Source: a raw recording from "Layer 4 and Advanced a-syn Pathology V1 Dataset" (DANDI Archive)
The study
Alpha-synuclein preformed fibrils, which seed Lewy-like aggregates, were injected into mouse primary visual cortex (V1), and neuronal calcium was imaged there in vivo months later. Layer 4 was followed in Scnn1a-Cre:GCaMP8s mice at 3-6 months, and advanced pathology in Thy1-jRGECO1a mice at 11-13 months.

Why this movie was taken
It is one of many runs collected to follow V1 activity, here a spontaneous run in live mouse 1159, 5 months after injection. The file does not say whether this mouse received fibrils or was a control. Two-photon imaging shows GCaMP8s, targeted mainly to layer 4 excitatory neurons; it brightens when they fire and does not label aggregates. Left: fluorescence, fixed contrast. Right: dF/F of the same field against each pixel's 30th percentile in this clip, 0% (black) to +69% (white); fine speckle is noise and embossed edges are tissue motion. The clip is an excerpt (raw frames 841-1440 of 3000, 10 per second), averaged in fours to 150 frames about 0.4 s apart, 0-59.6 s, rigidly aligned, downsized and smoothed, so very brief events are blurred. Bleaching is uncorrected. Scale not recorded; orientation may be rotated or mirrored.

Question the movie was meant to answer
What spontaneous activity do the labelled V1 neurons show in this mouse, where in the field, and when?

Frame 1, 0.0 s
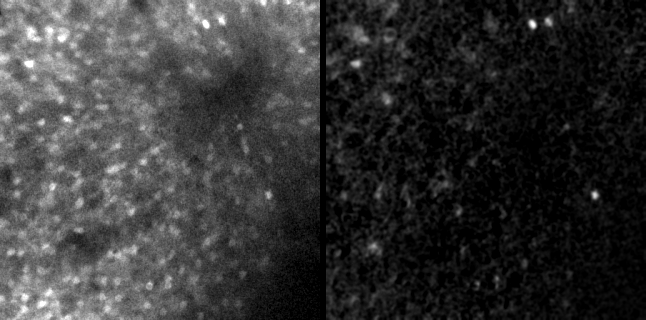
Layer 4 excitatory neurons, the main recipients of visual thalamic input in V1, fill this field as small, densely packed cell bodies in a glowing mesh of dendrites and axons. When one fires, voltage-gated channels admit calcium, GCaMP8s binds it and brightens, and the glow fades as calcium is pumped out and the sensor releases it. GCaMP8s responds strongly even to single spikes and has a half-decay near 0.2 s in mouse brain [PMC10060165], so at 0.4 s per frame one bright frame may reflect one or a few spikes, and their number cannot be read. The dark patch and dark margin hold few visible cells, probably because surface vessels or the window edge block light; cell loss cannot be read from them.

With no stimulus presented, recurrent cortical input, thalamic drive and behavioural state would set the firing. The run asks how that activity is distributed, and in the wider study whether synuclein pathology alters it; this mouse's treatment is unknown.

At this moment activity is sparse. Two neighbouring neurons near the dark patch and one isolated neuron by the dark margin are strongly raised in dF/F, with a few weaker cells in the denser tissue. Many somata that look bright in raw fluorescence barely register in dF/F, so their brightness is mostly resting signal, from expression level or baseline calcium, rather than a rise now. The neuropil is quiet, which argues against a population-wide event.

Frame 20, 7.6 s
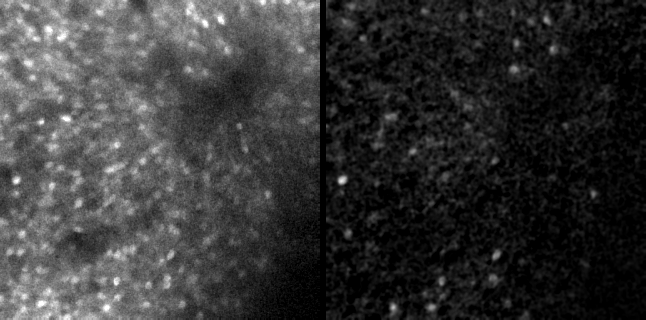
Spontaneous firing stays sparse but passes from one set of layer 4 neurons to another. The pair beside the dark patch were active together but not in step: one was brighter at first, its neighbour dominated by 1.2-2.4 s, and both had faded greatly by about 5 s. The isolated neuron by the dark margin also stayed bright past 2 s before declining. Because GCaMP8s signals usually decay within about a second after a short burst, these plateaus suggest repeated spiking rather than one burst decaying slowly.

Other cells had shorter turns: one in the upper field was bright at 2.0-2.4 s, weak by 4.0 s and gone at 4.4 s, and one in the lower field peaked near 5.2 s. By 7.6 s a neuron at the edge opposite the dark margin is strongest, with moderate activity in a few cells bordering the dark patch and others in the lower field. Shared input could link the nearby cells, but one episode cannot show it. The faint background haze fluctuates without a sustained rise, so it gives no clear sign of population-wide synchrony.

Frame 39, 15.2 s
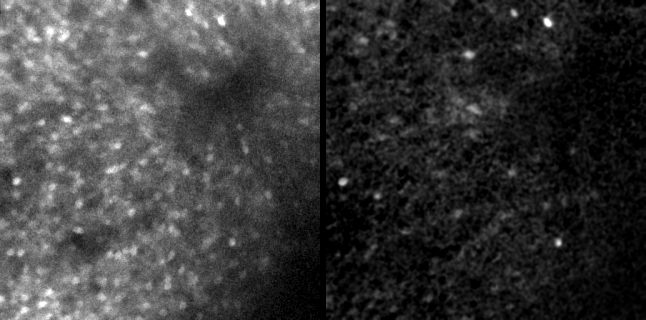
Some layer 4 neurons now fire repeatedly while others join only briefly. The neuron at the edge opposite the dark margin faded to a weak signal by 9.6 s, surged from 10.4 to 13.2 s, dimmed by 14.0 s and is still clearly raised. One above the dark patch was strong from 8.0 to 10.8 s, weak by 11.6 s and is bright again. These returns point to separate spiking episodes rather than one slow calcium decay.

At 10.4-10.8 s fluorescence lifts by roughly a tenth across the tissue, most in the lower central field, where one neuron goes from quiet to intense in a single step and then fades over about 1.6 s. This patchy, brief lift may be calcium entering many dendrites and axons together, because somata barely shift, although a small focus change could contribute.

Two neurons bordering the dark patch peaked together at 12.4 s, during a weaker lift of the tissue around them, and were dim together by 14.0 s. Now only the upper one has clearly rebounded, so any shared drive was not steady. Another cell toward the dark margin has just appeared.

A faint haze surrounds the lower cell of that pair. It may be calcium in local dendrites and axons, or out-of-focus cells, but small tissue movement could also contribute. Most labelled somata remain quiet.

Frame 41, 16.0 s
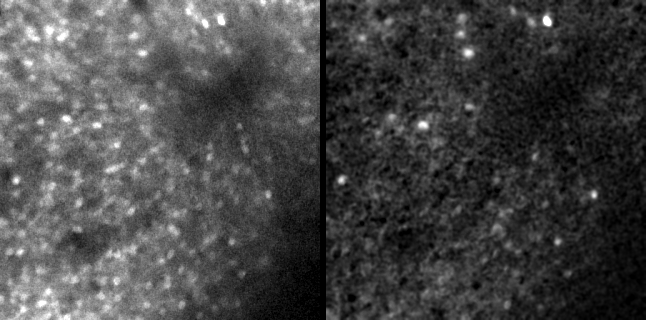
A broad fluorescence rise spreads through the tissue within 0.8 s while several layer 4 neurons switch on. Haze was weak at 15.2 s but is above a tenth over resting level almost everywhere by 16.0 s, including faintly the cell-poor areas. It could be calcium entering many dendrites and axons under shared drive, as V1 neuropil signals are known to be coherent over long distances [PMC5519560]. A focus change could also contribute, although somata shift by only a small fraction of their width.

The neuron above the dark patch brightens further, and the upper cell of the bordering pair stays active, so both are probably still spiking. The cell toward the dark margin holds through 15.6 s and then dims, consistent with a short burst ending as calcium clears. Another neuron nearer that margin rises in steps at 15.6 and 16.0 s. A cell in the denser tissue, another in the upper field and the immediate neighbour of the neuron above the dark patch all go from quiet to clear at 16.0 s. These last onsets coincide with the lift, so shared input is possible, while the others are staggered.

The local haze around the pair's lower cell is no longer distinct.

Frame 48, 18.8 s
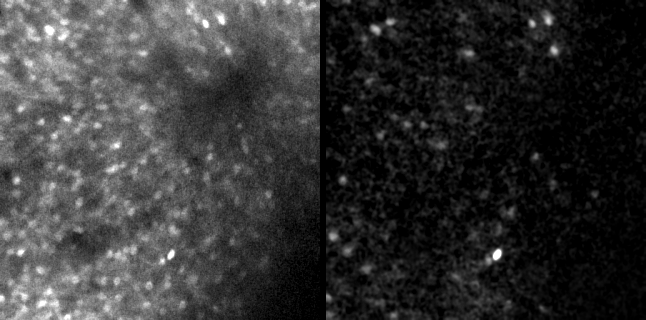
The broad rise lasts about 3 s and then drains, while a new cell takes over as the most active layer 4 neuron in the lower field. Haze stays high through 18.4 s and falls sharply at 18.8 s, even in the cell-poor margin, so the darkening is the end of that rise rather than silencing of resting tissue. Shared calcium in dendrites and axons could sustain it. However, inactive structures also change in relative brightness after 16.8 s, so the imaging plane probably slipped as well.

The lower-field cell was quiet at 16.8 s, rose with a smaller adjacent signal by 17.6 s, and has been intensely bright since 18.0 s. Holding that level for about 0.8 s suggests repeated spiking, though the display is saturated. The adjacent signal weakened and could be a second soma or one of its dendrites.

The neuron above the dark patch was joined from 16.0 s by its immediate neighbour; both were strong to 17.6 s and have since faded unevenly, the neighbour later. As they faded, another cell just below them rose at 18.4-18.8 s. Shared input could explain such local overlap, but chance remains possible. Toward the lower field edge, one neuron built up from 16.4 s, peaked near 17.2 s and is now weak. The dense-tissue cell that appeared at 16.0 s has also declined.

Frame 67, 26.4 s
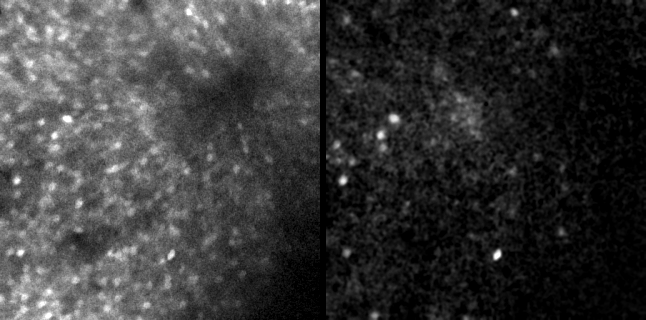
Activity narrows to a few persistently firing layer 4 neurons on the side opposite the dark margin. Most earlier cells fade by about 20 s, but at 20.4 s a neuron above the dark patch flashes brightly during a brief lift of the surrounding tissue and is weak again by 21.2 s, as expected of a short burst. Three cells on the far side rise between 20.4 and 21.6 s and stay active for at least 4 s, much longer than one short GCaMP8s transient, so they are probably spiking repeatedly. Their close onsets could reflect shared input, but their declines differ: the lowest has dropped to a moderate signal by 26.4 s, while the upper two are dimmer but still active. A neighbour just above the uppermost cell, only modestly raised until 25.2 s, is now strong.

The lower-field neuron fades by 24.0-25.2 s and is bright again now, a renewed firing episode.

A diffuse signal beside the dark patch has grown since 24.0 s and is also visible in raw fluorescence. It may be local neuropil activity or out-of-focus cells. A changing vessel shadow or focus shift could also contribute, as the wider background has lifted slightly.

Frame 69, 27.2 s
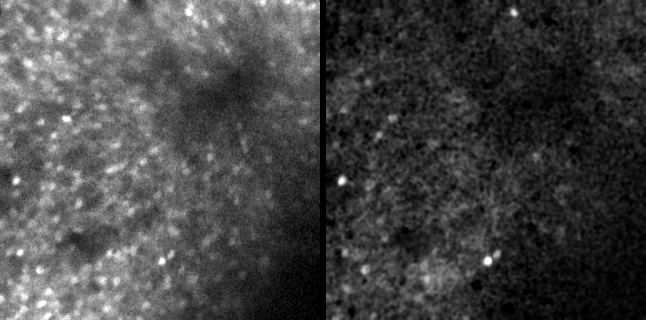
A broad fluorescence rise spreads again through the cell-rich tissue while individual layer 4 neurons trade places. By 27.2 s it has lifted more than a tenth across most of the field, most in a lower-field patch, but much less in the dark areas and margin. That would fit calcium entering dendrites and axons together under shared drive. The dark-edged spots in dF/F could then be silent somata left behind by brighter neuropil. However, some somata and processes in raw fluorescence also shift or fade, and the relative brightness of inactive structures changes, so movement or a focus change probably produces part of it.

The lower-field neuron dims sharply after 26.8 s as its small neighbour, faint at 26.8 s, becomes intensely bright. Both are now distinct compact bodies, so the adjacent signal seen at 18.8 s was probably a second soma rather than a dendrite.

Of the persistent far-side cells, the uppermost and its recently strong neighbour fade together in two steps, from reduced spiking or loss of focus. The middle one stays bright, probably still firing.

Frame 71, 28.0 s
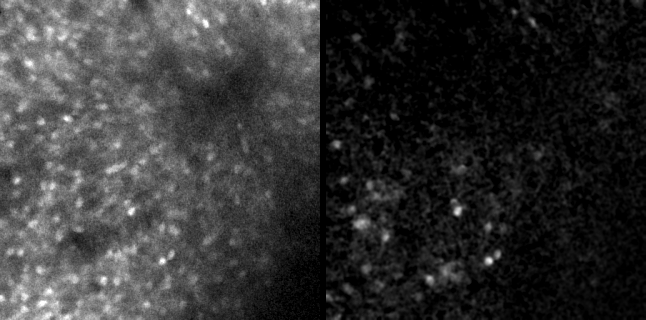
The broad rise collapses within 0.8 s, leaving a new group of compact active cells. The haze recedes first in the upper field at 27.6 s and nearly everywhere by 28.0 s. GCaMP8s in dendrites and axons could fall this fast after shared drive ends, and a region-by-region retreat would fit local neuropil. But upper-field somata change brightness in raw fluorescence as much of that region goes black in dF/F, so movement or refocusing remains likely and weakens the hint of a population event.

A neuron in the lower central field is unremarkable at 27.2 s, intensely bright at 27.6 s and dimmer at 28.0 s, consistent with a burst followed by calcium clearance. Two cells toward the far side brighten by 27.6 s: one holds its level, while the other peaks then and is already easing off. The persistent middle cell there fades in two steps, probably as its spiking ends. In the lower-field pair, the small neighbour dims toward its partner's moderate level. The lower patch persists in shrunken form beside a compact soma, so local neuropil activity may contribute. Some new cells may simply have entered focus.

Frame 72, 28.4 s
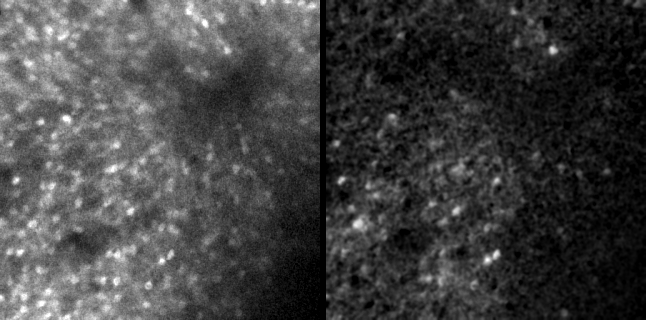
The broad lift returns across the cell-rich tissue only 0.4 s after collapsing, and shared neuropil activity and refocusing both remain plausible. It is strongest in the middle and lower tissue and weak beyond the dark patch, a regional pattern that would suit calcium entering dendrites and axons there. The small dark holes in dF/F could be silent somata within brighter neuropil. Yet somata in raw fluorescence also sharpen or fade, as expected if the imaging plane is still slipping through dense cells.

Against that background, a compact neuron just above the dark patch goes from little signal to intensely bright, and also brightens in raw fluorescence. It may have just fired, but could have moved into focus. Of the two far-side cells, one brightens further, suggesting continued spiking, while the other keeps declining step by step from its 27.6 s peak, as expected when firing slows and calcium clears. In the lower-field pair, the weaker cell rises to match its partner, so both are probably active, but this single-frame change does not show that they are driven together.

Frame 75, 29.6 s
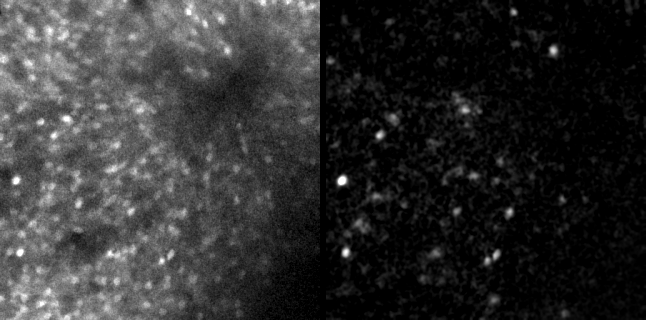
Firing peaks in breadth, with more layer 4 neurons clearly raised together near 29.2 s than at almost any other moment so far, then gathers into a few strong cells opposite the dark margin. Roughly one labelled soma in twelve stands above its local surroundings at 29.2 s, but their onsets are staggered, so this is overlapping recruitment rather than a clear volley. One cell at the far edge, moderately raised at 28.4 s, is intensely bright from 28.8 s and stays so, which suggests repeated spiking. A cell below it and another above it emerge by 28.8 s, peak near 29.2 s and then dim, as expected when calcium clears after a burst. Their near-common onset hints at shared input, but refocusing could also have revealed them together.

The neuron just above the dark patch stays strong for more than a second, making brief passage through focus less likely. A compact cell and patch at the dark patch's lower border brighten at 28.8-29.2 s, then weaken, perhaps a local burst with neuropil activity. In the lower-field pair, the lower cell fades more, so its partner now leads slightly.

The broad haze drains in two steps to near baseline by 29.6 s while these somata remain. That is slow enough for GCaMP8s in dendrites and axons to clear after shared drive, though returning focus could also contribute.

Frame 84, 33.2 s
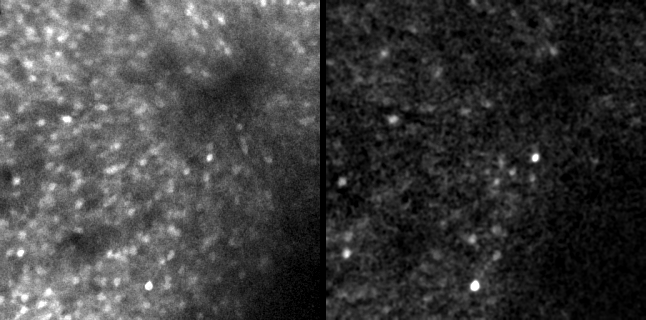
Activity passes from the far-side group to two layer 4 neurons nearer the middle of the field. One far-side cell, faint at 29.6-30.0 s, climbs to a peak by 30.8 s and then fades to a moderate level, while its neighbour just below is nearly gone by 32.0 s. The intense cell at that edge declines gradually, and the neuron above the dark patch fades too, probably as their spiking slows.

Below the dark patch, one neuron goes from faint at 32.0 s to bright at 32.8-33.2 s. In the lower field, another appears as a ring at 32.8 s, as expected of GCaMP excluded from the nucleus, then becomes intensely bright by 33.2 s. A thin, faint process now extends from it toward the lower-field pair. This is probably a dendrite filling with calcium during a strong burst, but it does not show a connection.

The background haze drops unevenly at 31.2 s and returns across the tissue by 32.8 s. Somata hold their positions and inactive structures keep their relative brightness, so shared neuropil calcium is at least as plausible here as movement.

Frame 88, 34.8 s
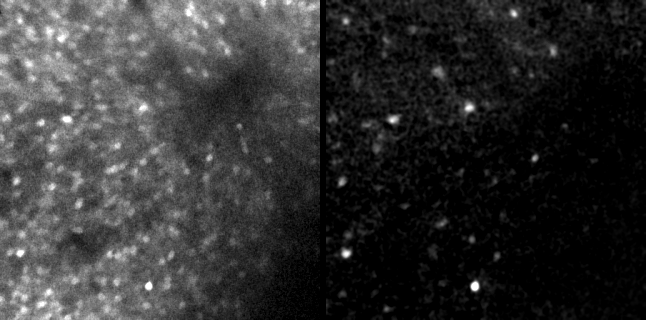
Activity shifts again, with one of the two recently recruited layer 4 neurons winding down while the other keeps firing. The neuron below the dark patch holds its brightness to 33.6 s, then steps down through 34.8 s as its GCaMP8s signal clears, so its spiking has probably slowed. The lower-field neuron stays intensely bright for over 1.5 s, which suggests repeated spiking. Its thin process is fainter by 34.4 s and hard to see by 34.8 s, perhaps because dendritic calcium has dropped or the process has left focus.

A cell on the far side of the dark patch emerges at 34.0 s, is intense by 34.4 s and remains strong, and it also brightens in raw fluorescence. A persistent far-side neuron strengthens at about the same time, and several upper-field cells appear at 34.0-34.8 s, so shared input is possible, though their onsets are staggered.

The haze now splits by region: upper-field tissue stays more than a tenth above resting level through 34.4 s, while the lower field and cell-poor margin darken, briefly rebounding at 34.0 s. A uniform signal shift would not do this. Local neuropil activity accompanying the new upper cells fits better, although a tilt or uneven focus shift remains possible.

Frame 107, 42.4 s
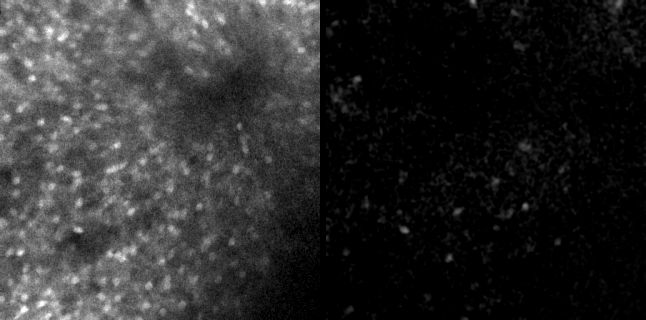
Layer 4 firing winds down to one of its sparsest states in this clip. The neuron beside the dark patch that emerged at 34.0 s stays strong to 36.0 s but is weak by 37.2 s. The lower-field neuron and the lowest far-side cell fade more gradually, reaching low signal by about 40 s, though the far-side cell rebounds weakly before 42.4 s. These staggered declines outlast GCaMP8s clearance after one burst, so spiking probably tapered cell by cell rather than being shut off together. Falling recurrent drive or a change in behavioural state could underlie this, but neither is measured here.

A few neurons take brief turns meanwhile. Two adjacent far-side cells appear by 36.0 s, and the upper one stays active to 38.4 s. Another, bordering a small dark hollow that is probably a vessel, is faint at 38.8 s, then peaks twice, near 39.6 and 41.2 s, with a dip between, also in raw fluorescence. It is weak by 42.4 s, suggesting two bursts in quick succession.

Background dF/F also falls in the upper field, so a focus or signal shift may exaggerate the final quiet.

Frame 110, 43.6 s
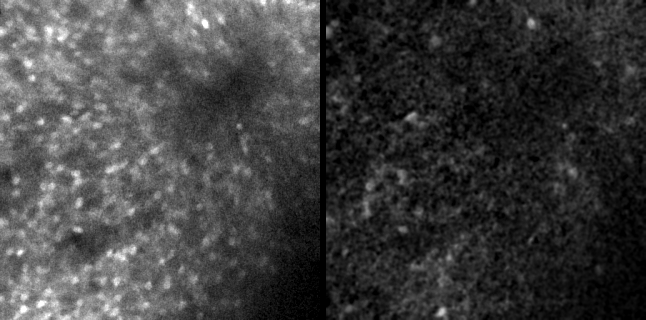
Layer 4 stays nearly silent until 43.2 s, then brightens broadly in a single 0.4 s step. The sudden rise is strongest in the cell-rich tissue, so it could be calcium entering many dendrites and axons under shared drive. Somata hold their positions better than in the earlier rises, which weakens sideways movement as the explanation. The lift also reaches the dark patch and, faintly, the margin, so a focus or signal shift remains plausible, and one frame cannot settle it.

Several compact cells emerge with it. An upper-field neuron above the dark patch goes from little signal to bright, in raw fluorescence too, so it has probably just fired. Others appear in the denser tissue and at the lower field edge, though the general lift may exaggerate the weaker ones.

The neuron bordering the vessel-like hollow had not finished at 42.4 s, as I suggested: it stays raised through 43.2 s and dims only now, perhaps because low-rate spiking continued.

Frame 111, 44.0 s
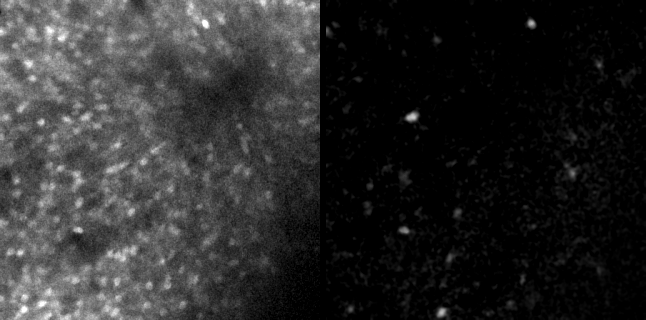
The broad rise collapses within 0.4 s, leaving a few layer 4 neurons clearly active. Dendritic and axonal calcium could start to clear this fast with GCaMP8s after a brief shared drive. However, dF/F across much of the cell-rich tissue falls to or below baseline, and raw fluorescence dims broadly while somata stay largely in place. A brief focus or signal shift is therefore likelier, weakening the case for a population burst.

The neurons that stand out are probably firing, because they hold or gain signal as their surroundings darken. The dense-tissue cell strengthens clearly, while the upper-field neuron above the dark patch and the one at the lower edge stay bright. Several weaker cells on the far side fade, so the general lift had probably exaggerated them.

The neuron bordering the vessel-like hollow keeps nearly the same signal as at 43.6 s and looks brighter mainly because the haze around it has gone. Low-rate spiking may continue there, but a new burst is not shown.

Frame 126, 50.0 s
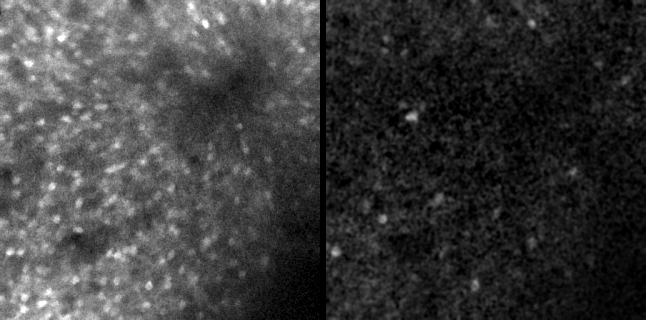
Layer 4 firing moves to two neighbouring neurons beyond the dark patch, then returns to scattered cells in the denser tissue. The two are still modest at 44.8 s, strongest together at 47.6-48.0 s, dimmer at 48.8 s and weak by 50.0 s. Several seconds of signal suggests repeated spiking, and their overlap hints at shared input. The local haze around them at 47.2 s may be calcium in nearby dendrites and axons, although out-of-focus cells could contribute.

Elsewhere, turns are brief or interrupted. At 45.6-46.0 s several separated cells brighten as the lower-field haze lifts: the upper-field neuron above the dark patch, the dense-tissue cell and a lower-field neuron seen as a nucleus-sparing ring. Shared input could have recruited them. The ring cell vanishes by 47.2 s and returns more weakly at 50.0 s. The dense-tissue cell fades through 48.8 s and is clear again now, so it probably fired in separate episodes. The neuron by the vessel-like hollow recovers only weakly around 48.8 s before fading.

The broad darkening at 44.4-44.8 s drops about a tenth below resting level across the cell-rich tissue, so it is probably a focus or signal shift rather than network silencing. The even lift at 50.0 s, which reaches the cell-poor areas, could be another shift or shared neuropil calcium.

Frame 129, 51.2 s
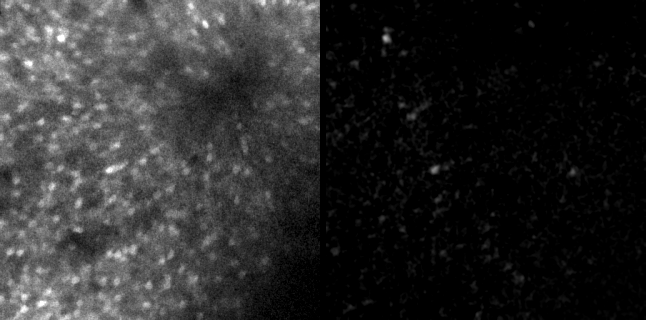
Layer 4 activity narrows again, with two neurons standing out as most others fade. A cell in the upper field, on the side opposite the dark margin, goes from faint at 50.0 s to clear at 50.4 s and holds to 51.2 s, in raw fluorescence too, so it is probably spiking repeatedly. In the middle of the dense tissue, another emerges only at 51.2 s with a raw brightening, probably the start of a burst. Its elongated raw outline could be a soma with a process or two touching cells.

The dense-tissue cell that returned at 50.0 s dips at 50.4 s, partly recovers at 50.8 s and weakens again, so its firing is probably intermittent. Three cells in the lower half fade over about a second, as expected when spiking stops and calcium clears. However, dF/F falls across the whole field at 50.8-51.2 s, including the cell-poor margin, so a signal or focus shift probably exaggerates their decline and does not show network silencing.

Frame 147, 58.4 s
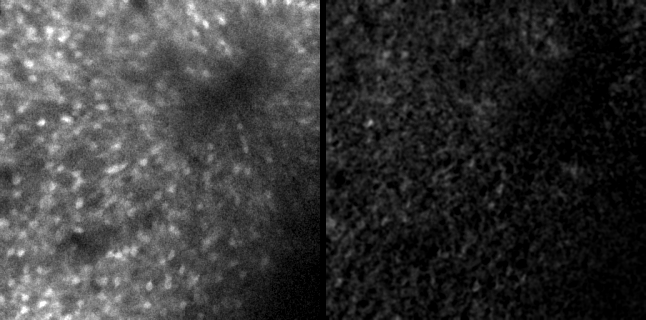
Layer 4 firing falls to its lowest level in the clip, with single neurons taking brief turns. The mid-tissue cell that stood out at 51.2 s is faint again at 51.6 s, so the burst I thought was starting did not last, and the upper cell has weakened by 52.4 s. The mid-tissue cell's elongated raw outline persists, so the shape is resting structure. A neuron in the dense tissue is bright at 52.4 s, one near the dark margin from 52.8 to 54.4 s and one in the lower field at 56.0-56.8 s. Each then fades within about a second, as expected when GCaMP8s clears after spiking stops. At 54.8-55.2 s and again at 58.0 s almost no cell stands out.

Two neighbouring upper-field neurons behave differently. Both are weakly raised at 52.4-53.6 s, quiet at 54.8 s and raised again after 56.0 s, and one is clearly brighter, peaking near 56.8 s. Intermittent low-rate spiking, perhaps from shared input, could explain this.

At 58.4 s another far-side neuron stands out, probably firing. The haze that appears with it has an embossed texture, a sign of slight sideways movement. Movement or refocusing may therefore contribute, but calcium in neuropil cannot be excluded.

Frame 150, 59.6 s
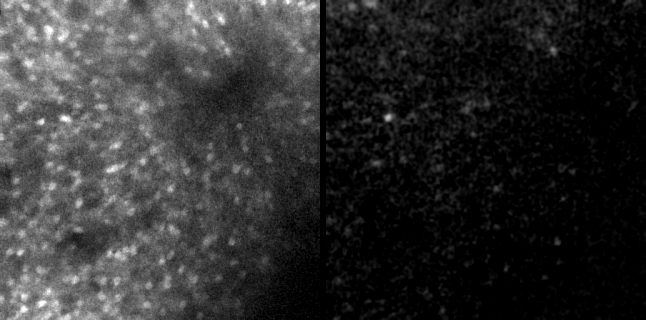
The clip ends with layer 4 firing still sparse, as activity switches between two neighbouring far-side neurons. The cell that stood out at 58.4 s falls to about half its dF/F by 58.8 s, probably as a short burst ended. Its neighbour toward the dark patch brightens then, peaks at 59.2 s and is still strong at 59.6 s, in raw fluorescence too, so it is probably firing repeatedly. Both somata remain visible, so these are two cells, but their order does not show that one drives the other.

Another neuron just below them is raised at 58.8-59.2 s and then fades, while one above the dark patch rises gradually from 58.4 s and stays modestly raised. The embossing goes by 59.2 s, but haze lingers in the upper and far-side tissue around these active cells. Local neuropil activity may therefore contribute, besides any movement.

Across this minute, firing is mostly staggered and concentrated in the cell-rich tissue, and it thins over the last 20 s. The repeated broad lifts could include shared neuropil drive, but the somata show no convincing population burst. With treatment unknown, this pattern cannot be attributed to synuclein pathology.

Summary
Layer 4 excitatory neurons receive thalamic and recurrent cortical input. Spiking admits calcium, GCaMP8s brightens, and the signal fades as calcium is cleared. With no stimulus, a small, changing subset of these neurons fired while most labelled somata stayed near baseline: typically 3-4% stood clearly above their surroundings at once in the first 40 s, and about 1% in the last 10 s.

A pair above the dark patch and an isolated cell by the dark margin led at 0.0 s and were followed by short turns in other cells. At 21-26 s, persistent firing occurred opposite the dark margin, and a lower-field neuron became intense again at 26.4 s. Far-side cells dominated at 28.8-30.8 s, then more central cells at 33-36 s. Activity thinned by 42.4 s, with new cells prominent at 43.6-46.0 s, a neighbouring pair at 47.6-48.0 s, and brief single-cell turns until 59.6 s.

Some signals lasted seconds, which suggests repeated spiking. Broad lifts of about a tenth recurred at 10.4, 15.6-18.4, 27.2, 28.4-28.8, 33, 43.6 and 50.0 s. Changes in resting structure point to focus slip during those at 16.8-18.4 and 27.2-28.0 s. In the others somata barely moved, so shared neuropil calcium is at least as plausible. The drop below resting level at 44.4-44.8 s is probably a focus or signal shift.

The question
The movie answers partly. Spontaneous activity was sparse, mostly staggered and scattered through the cell-rich tissue. It appeared above the dark patch and by the margin at 0.0 s, in far-side and lower-field cells at 26.4-29.6 s, in a few scattered cells at 44.0 s, and in a few far-side and upper cells at 59.6 s. The broadest overlap was near 29.2 s, about one soma in twelve, and exceeded chance only under some activity thresholds, so no convincing burst of somata is shown.

Spike counts, brief events and fine synchrony are lost to averaging, and focus shifts make weak cells and part of the late decline uncertain. Poor visibility in the dark areas prevents a fair spatial comparison. This one-minute excerpt, with unknown treatment and no aggregate label, cannot show an effect of synuclein.

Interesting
1. A neuron above the dark patch is strong at 0.0 s with its neighbour, and a cell at the same place is strong at 44.0 s without it. This suggests that neighbours can be recruited together or separately. I am fairly confident it is the same cell, but not about shared input. Correlations across all 3000 raw frames, compared with time-shifted data, would test this.

2. Some neurons stay bright for seconds, including the far-side edge cell at 28.8-29.6 s and beyond. This could reflect sustained spiking, or slow calcium clearance in unhealthy or strongly expressing cells. I moderately favour spiking, because the decays vary. Targeted electrical recording with imaging would separate these.

3. The broad lifts differ in where they are strongest; at 34.4 s upper-field tissue stays raised while the lower field has fallen back. This fits regional neuropil drive, perhaps linked to behavioural state, better than a uniform signal shift, but uneven focus change is possible. My confidence is moderate at best. A calcium-insensitive label, multi-plane imaging and a record of running and pupil size would help.

